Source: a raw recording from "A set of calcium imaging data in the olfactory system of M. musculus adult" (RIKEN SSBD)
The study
The authors use in vivo two-photon GCaMP imaging at several levels of the adult mouse olfactory system, from sensory neurons to mitral/tufted (M/T) cells, to compare activity during nasal airflow and during odors at several dilutions.

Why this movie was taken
It is one of a series of short scans of the dorsal olfactory bulb recording ongoing activity in M/T cell dendrites in glomeruli of an anesthetized mouse. The indicator is GCaMP3 (brighter when calcium rises). No odor is listed; sniff times and airflow condition are unknown. Both panels show the same 509 x 64 µm strip, 0.66 µm per displayed pixel. Top: lightly smoothed fluorescence, fixed contrast. Bottom: dF/F against the mean of the whole movie, 5 µm blur; black no change, red +12%, yellow +32%, white +60% or more, blue -10%, cyan -20%. Because the baseline is the movie's own mean, blue means below average, not necessarily inhibition. 120 frames, 0.069 s apart, 0.0 to 8.2 s. Motion and bleaching are uncorrected, so shifts or slow drift can mimic signal. Individual glomeruli are not labeled.

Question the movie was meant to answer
Without a listed odor, does calcium in M/T cell dendrites change over time, and if so where and with what timing?

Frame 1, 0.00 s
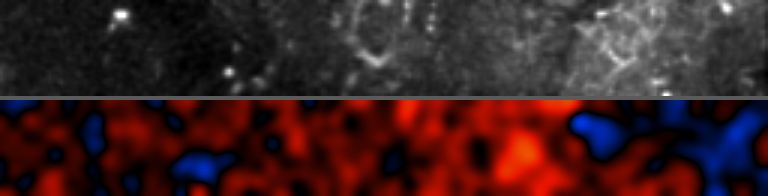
The mitral and tufted (M/T) cells of the dorsal olfactory bulb are filmed here at their input stage, the glomeruli. From other work, sensory axons carrying the same odorant receptor converge on a glomerulus and release glutamate onto M/T apical tufts. Calcium then enters these dendrites through NMDA receptors and voltage-gated channels, and GCaMP3 reports it with a lag and a decay of a few hundred milliseconds. Local interneurons shape the response. Without odor, M/T dendrites can still be driven by breathing, since some sensory neurons respond to airflow itself, or by intrinsic bursting of external tufted cells. The test is whether calcium fluctuates, and whether each glomerulus keeps its own timing.

At the start, calcium may already differ between neighbouring territories. The neuropil beside the brightest, finely branched patch, probably a glomerular tuft, averages about 8% above its movie mean, with its highest spots near 15%. The tuft itself sits close to its mean, and the tissue beyond it is slightly below. Resting brightness, which also reflects indicator expression and dendrite density, is therefore a poor guide to which site is active at this moment. The raised neuropil could be catching the end of a spontaneous or breath-driven event. Bleaching would also lift early frames, but the rest of the strip is raised by only 2–4%, so it probably does not explain all of the difference. One frame cannot settle this.

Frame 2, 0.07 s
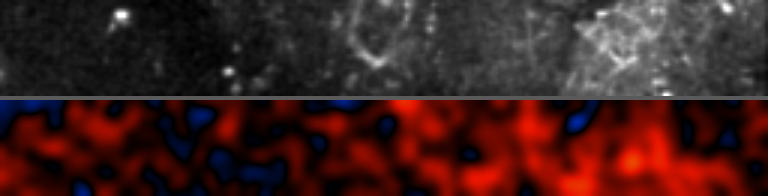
M/T dendrites in the finely branched patch, the probable glomerular tuft, may be starting to take up calcium. Within one 69 ms step the patch average went from about 1% to about 7% above its movie mean, with many parts near 10%, and the tissue just beyond it went from slightly below its mean to about 3% above, while one corner of the patch stayed low. The neighbouring neuropil, highest a moment ago, eased from about 8% to 6%, and the far, dim tissue did not change.

A rise spanning much of a glomerulus-sized territory would fit shared sensory input or synchronized external tufted cells depolarizing many tufts together. Bleaching cannot produce an increase, and the bright landmarks moved sideways by no more than a few tenths of a micrometre. A small focus shift remains possible, and one step is little evidence by itself. A real GCaMP3 transient should persist or grow over the next few frames.

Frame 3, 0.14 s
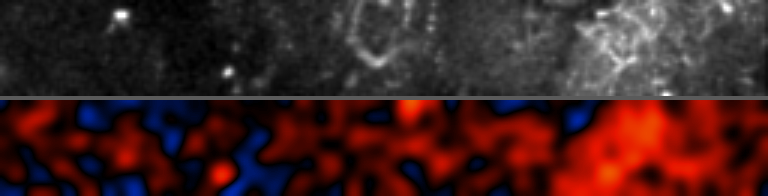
Calcium in the M/T dendrites of the probable glomerular tuft may still be rising, and the rise now fills most of the branched patch. The patch average has gone from about 7% to 9% above its mean, with much of it at 10–14%, and the separate hot spots have merged. The tissue just beyond it rose alongside, to about 5%. Growth over a second step across a whole territory argues against single-frame noise, though the change is still small.

The adjacent neuropil did not join in: it eased again, to about 3–4%, so the step in signal now falls near the patch's own border. That fits one glomerulus recruiting its tufts together, through shared sensory input or coupled external tufted cells, while its neighbour follows a different time course, possibly the decay of an earlier event. Neither bleaching nor a uniform brightness change would raise one territory while lowering the next. A shift in depth could still contribute, but the fine branches did not sharpen further as the signal grew. One corner of the patch's border stays below average. The distant tissue shows only flicker.

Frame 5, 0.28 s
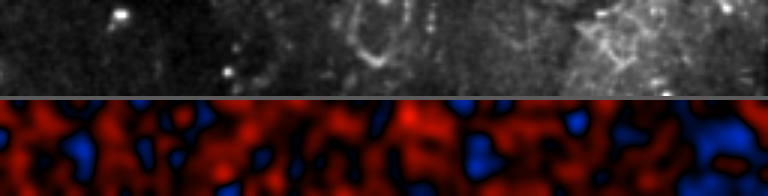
The M/T dendrites of the probable glomerular tuft have finished a brief pulse. Their average fell from about 9% above the mean at 0.14 s to 5% at 0.21 s and 1% at 0.28 s, and the tissue beyond the patch fell with it, from about 5% to slightly below average. The fall is quick, but it is spread over two steps and does not rule out calcium. In other cells GCaMP3 fluorescence decays in about 0.22 s [PMC4630588], and returning to the movie mean is not the same as returning to rest, so the signal need not have decayed completely. The fine branches kept their sharpness while the signal fell, which gives no support to a change of focus, although a small depth shift cannot be excluded. Such a small drop below the mean cannot be read as inhibition.

The adjacent neuropil kept declining smoothly, from about 8% at the start to 2% now, while the region around the ring-shaped structure changed much less. A gradual fall of this kind suits GCaMP3 unbinding calcium after an event that began before the recording, though its onset was not seen. A small area beside the ring stays modestly raised, also without a clear onset.

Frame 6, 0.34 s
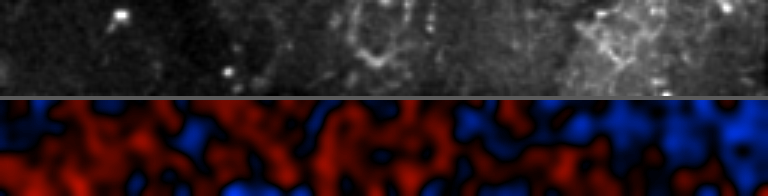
The M/T dendrites of the probable glomerular tuft have slipped a little further, to about 1% below their movie average, while the tissue beyond them is about 4% below. The upper part of the patch is the lower one, by perhaps 5%, and it merges with the low tissue beyond; the lower part is patchy around its mean. The laser probably reaches the lower part some tens of milliseconds later in each frame, so this difference could be one of time rather than of place within the glomerulus. Inhibition by periglomerular cells cannot be read from so small a step. Fine-branch sharpness is unchanged, so a growing focus error is not evident either.

The adjacent neuropil has now come down to its mean, completing a decline of about 8% over a third of a second. The modest rise beside the ring-shaped structure has also weakened and had no clear onset, so it was probably flicker or slow drift.

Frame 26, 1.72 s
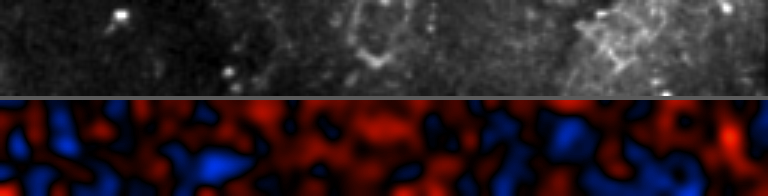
The M/T dendrites of the probable glomerular tuft now brighten and dim as a steady rhythm. Pulses peak at 0.48, 0.83, 1.24 and 1.58 s, about 0.36 s apart, each taking the patch average to roughly 6–8% above its mean and then to about 2–4% below. The tissue beyond the patch pulses in step, so it may belong to the same glomerulus, while the adjoining neuropil hardly follows. By 1.72 s the latest pulse has fallen back to the mean.

A rate near 2.8 Hz fits breathing under anesthesia, where the mean interval between sniffs was about 0.41 s in one study and most tufted cells locked to sniffing without odor [PMC7378796]. Airflow-driven glutamate release is therefore a good candidate; synchronized external tufted cells could add to it. Each pulse takes about 0.15 s to rise and 0.2 s to fall, within reach of a GCaMP3 ripple riding on raised calcium. Breathing could also move the bulb, but sideways shifts stay near 0.1 µm and the branches do not sharpen with the pulses. Movement in depth is not excluded.

One small, thin process beyond the patch behaved differently. It was already raised by about 1.2 s, climbed to about 16% at 1.65 s and is still about 13% up at 1.72 s, outlasting the pulse. That persistence suits local calcium entry, though the tissue there is dim.

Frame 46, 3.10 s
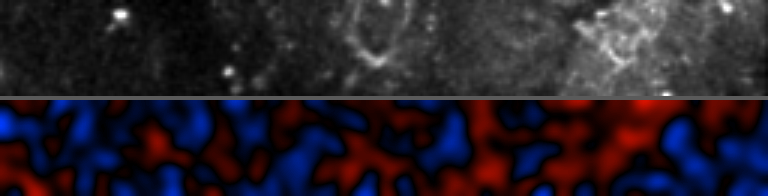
The M/T dendrites of the probable glomerular tuft keep their rhythm through this interval, with pulses at 1.93, 2.27, 2.69 and 3.03 s. Three reach about 5% above the patch mean, but the one at 2.27 s barely rises above it and is followed by a deeper dip, to about 7% below, at 2.4–2.5 s. Timing is therefore steadier than size, as expected if each breath delivers a variable drive to the same glomerulus, although variable movement could also do this. At 3.10 s the latest pulse is already fading. The adjoining neuropil shows only weak changes, and after the last two pulses its highs come one frame later than the tuft's, at 2.76 and 3.10 s.

Two local events do not follow the rhythm. The small process beyond the patch faded gradually, from about 13% at 1.72 s to its average near 2.1 s. That slow decline suits GCaMP3 after local calcium entry, though it happened once. Then a compact process at the corner of the tuft's border brightened from about 2.55 to 2.89 s, while the branches next to it kept their shape and position. That favours local calcium in one dendrite or cell process over sideways movement; a very local change in depth remains possible.

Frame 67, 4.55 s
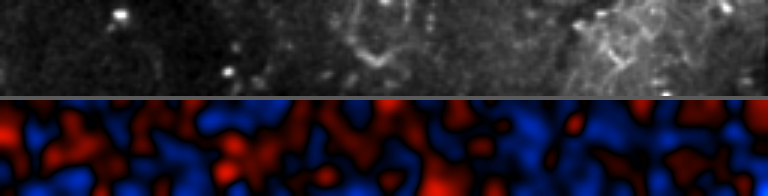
The M/T dendrites of the probable glomerular tuft continue to pulse without any lasting change in calcium. Peaks come at 3.38, 3.72, 4.07 and 4.41 s, each about 3–5% above the patch mean and separated by dips to about 4–6% below, and by 4.55 s the signal is falling again. The interval is still 0.34–0.36 s, so the drive is regular, as breathing is under anesthesia. The falls last about 0.2 s and need not be complete at the dips, so GCaMP3 kinetics do not exclude calcium.

The adjoining neuropil reached its lowest point, about 4% below average, at 4.41 s, as the tuft peaked. Over the movie so far its weaker cycle runs about 0.09 s, or a quarter cycle, behind the tuft's. A rigid movement of the tissue should make neighbouring territories change together or in opposition, so this lag favours each glomerulus receiving its input at its own breathing phase, which airflow-driven sensory neurons could provide. Uneven tissue movement could still imitate it.

The compact process at the tuft's corner brightened a second time, from about 4.1 s, and is still bright at 4.55 s after the tuft's pulse has ended. Its neighbours did not move with it, so local calcium entry again seems more likely than lateral movement.

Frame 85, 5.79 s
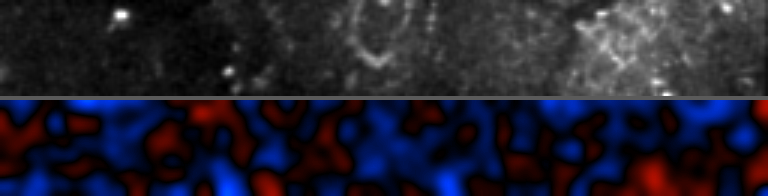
The M/T dendrites show no lasting change in calcium, but neighbouring territories brighten and dim at different phases of the same rhythm. The tuft peaks at 4.75, 5.17 and 5.51 s, about 3% above its mean, and dips to 5–7% below, including at 5.37 and 5.72 s. By 5.79 s it is rising through its mean again.

The adjoining neuropil becomes more active in this interval. It rises to about 3% above average at 5.24 s and again at 5.51–5.58 s, with its brightest parts near 10%, each time peaking about one frame after the tuft. The second rise then fades over about 0.2 s and shrinks toward the border, while the tuft has already gone dark. This extends the quarter-cycle lag seen earlier and suits two glomeruli driven at different moments of each breath better than one rigid movement. A tilt of the tissue with depth cannot be ruled out without a breathing record or an inert marker.

The corner process of the tuft dimmed at about 4.75 s, ending a bright period of roughly 0.6 s that spanned two tuft pulses. It therefore does not simply follow its glomerulus.

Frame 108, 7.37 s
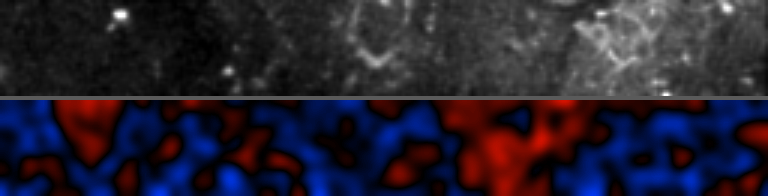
The M/T dendrites of the probable glomerular tuft hold the same rhythm, but its size varies widely. Pulses at 5.86, 6.20 and 6.55 s only reach about 1–2% above the mean, after dips of 8–10% below, the deepest so far. The pulse at 6.89 s is then the largest since about 1.6 s, reaching about 8%, and the next, at 7.24 s, about 4%. The tissue beyond follows closely. Breath-to-breath variation in sensory drive, or in movement, could change the size while leaving the timing near 0.36 s.

The adjoining neuropil again trails the tuft, reaching about 4% above average at 5.93 s and at 7.31–7.38 s, when the tuft is already falling. The last pulse therefore seems to move from the tuft into the neuropil. A wave travelling inside cells is unlikely, because the tuft and the tissue beyond it rise without measurable delay and the apparent early start at 7.17 s lies in the part of the frame scanned last. The lag recurs at the same quarter of a cycle as before, which strengthens the case for two territories with their own breathing phases. Airflow could recruit glomeruli in that order; movement in depth remains untested.

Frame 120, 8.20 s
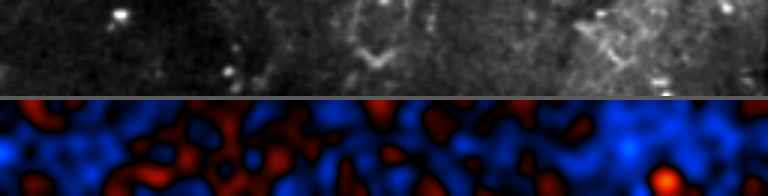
The M/T dendrites of the probable glomerular tuft end the movie still pulsing, with no lasting calcium change. A weak pulse at 7.58 s barely clears the mean; the tuft then sinks to about 9% below at 7.79 s, rises to about 4% above at 7.92–7.99 s and falls again to about 5–6% below by 8.13–8.20 s. The adjoining neuropil stayed about 2–4% up until 7.5 s while the tuft was low, so the two territories remain out of step. The regular interval of about 0.36 s suits anesthetized breathing, and the 0.2 s falls do not conflict with GCaMP3.

Two small structures add their own events. One limb of the ring-shaped structure brightened from 7.79 s, peaked near 17% at 7.92 s and faded over about 0.2 s, with no matching change in the rest of the ring. A compact structure at the tuft's edge rose to about 15% at 7.86–7.99 s, weakened at 8.06–8.13 s, then recovered to nearly 20% as its surroundings dimmed. Local calcium entry into single processes could do both. The limb's brief rise and gradual fade look most like a calcium event, while the compact structure also changed outline, so slight movement of a small bright object is harder to exclude there. The fluctuations themselves are clear; without a respiration record or inert marker, calcium is their likely but unproven cause.

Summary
In each glomerulus, M/T dendrites take in calcium when sensory axons release glutamate onto them; external tufted cells can synchronize this and local interneurons limit it. Here the probable glomerular tuft brightened and dimmed 23 times between 0.14 and 8 s, once every 0.36 s (2.8 Hz), by about 10% from peak to dip, with no sustained rise. The tissue beyond it pulsed in step. The adjoining neuropil carried a weaker version of the same rhythm about 0.08 s later, roughly a quarter cycle, in both halves of the movie. The ring-shaped structure and the far tissue showed no clear rhythm.

That rate fits breathing under anesthesia, reported at 2–4 Hz, when most tufted cells lock to sniffing even without odor [PMC7378796]. The pulses rise in about 0.15 s and fall in 0.2 s. GCaMP3, which decays in about 0.22 s in other cells [PMC4630588], can carry such a ripple if calcium does not return to rest between breaths. Slower or more local events also occurred: an initial decline in the neuropil over 0.4 s, and brightening of single processes for a few tenths of a second.

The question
Probably yes. Fluorescence in the M/T dendrites clearly changes without a listed odor. Where: mainly the probable tuft and the tissue beyond it, more weakly the neighbouring neuropil. When: every 0.36 s, with the neuropil following by about 0.08 s. Single cycles are clear at 1.58, 3.03, 6.89 and 7.92–7.99 s, and the lag at 5.51–5.58 and 7.24–7.38 s.

Calcium is the better explanation, but it is not proven. Sideways movement stayed near 0.1 µm, too little to give a 10% swing, and the sharpness of the fine branches did not follow the rhythm. A rigid movement should also shift neighbouring territories together or in opposition, not by a quarter cycle. Two other scans of this series show several glomeruli at 2.8–2.9 Hz with different lags, despite a different frame rate, so this is not a sampling artefact. Movement in depth remains possible, no breathing record is available, and glomerular identity is only inferred.

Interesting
1. Neighbouring territories keep one rhythm at different phases. Airflow-sensitive sensory axons that fire at different moments of the breath could produce this, with mitral and tufted cells or local inhibition adding delay. I am confident of the rhythm and fairly confident of the lag, less so of the cause. Recording respiration, imaging a calcium-insensitive red marker alongside GCaMP3, and blocking the naris would separate input from movement.

2. Small processes light up independently of the tuft. One at the tuft's corner did so twice, at 2.55–2.89 s and from about 4.1 to 4.7 s; a thin process beyond the tuft peaked at 1.65 s and faded by about 2.1 s; one limb of the ring-shaped structure peaked at 7.92 s. Their neighbours kept their shape, which suits local calcium in single dendrites or cells. A compact structure at the tuft's edge, high at 8.20 s, also changed outline and is less certain. Fast volumetric imaging would show whether these follow a process in three dimensions or a change in focus.

3. The tuft's average drifts down by about 4% over the movie, mostly in the first two seconds, although a large pulse returns at 6.89 s. Bleaching probably contributes, but the neuropil does not share the slow decline after its initial fall, so declining tonic drive or slow drift in depth could add to it. Varying laser power and imaging after a dark pause would test this.

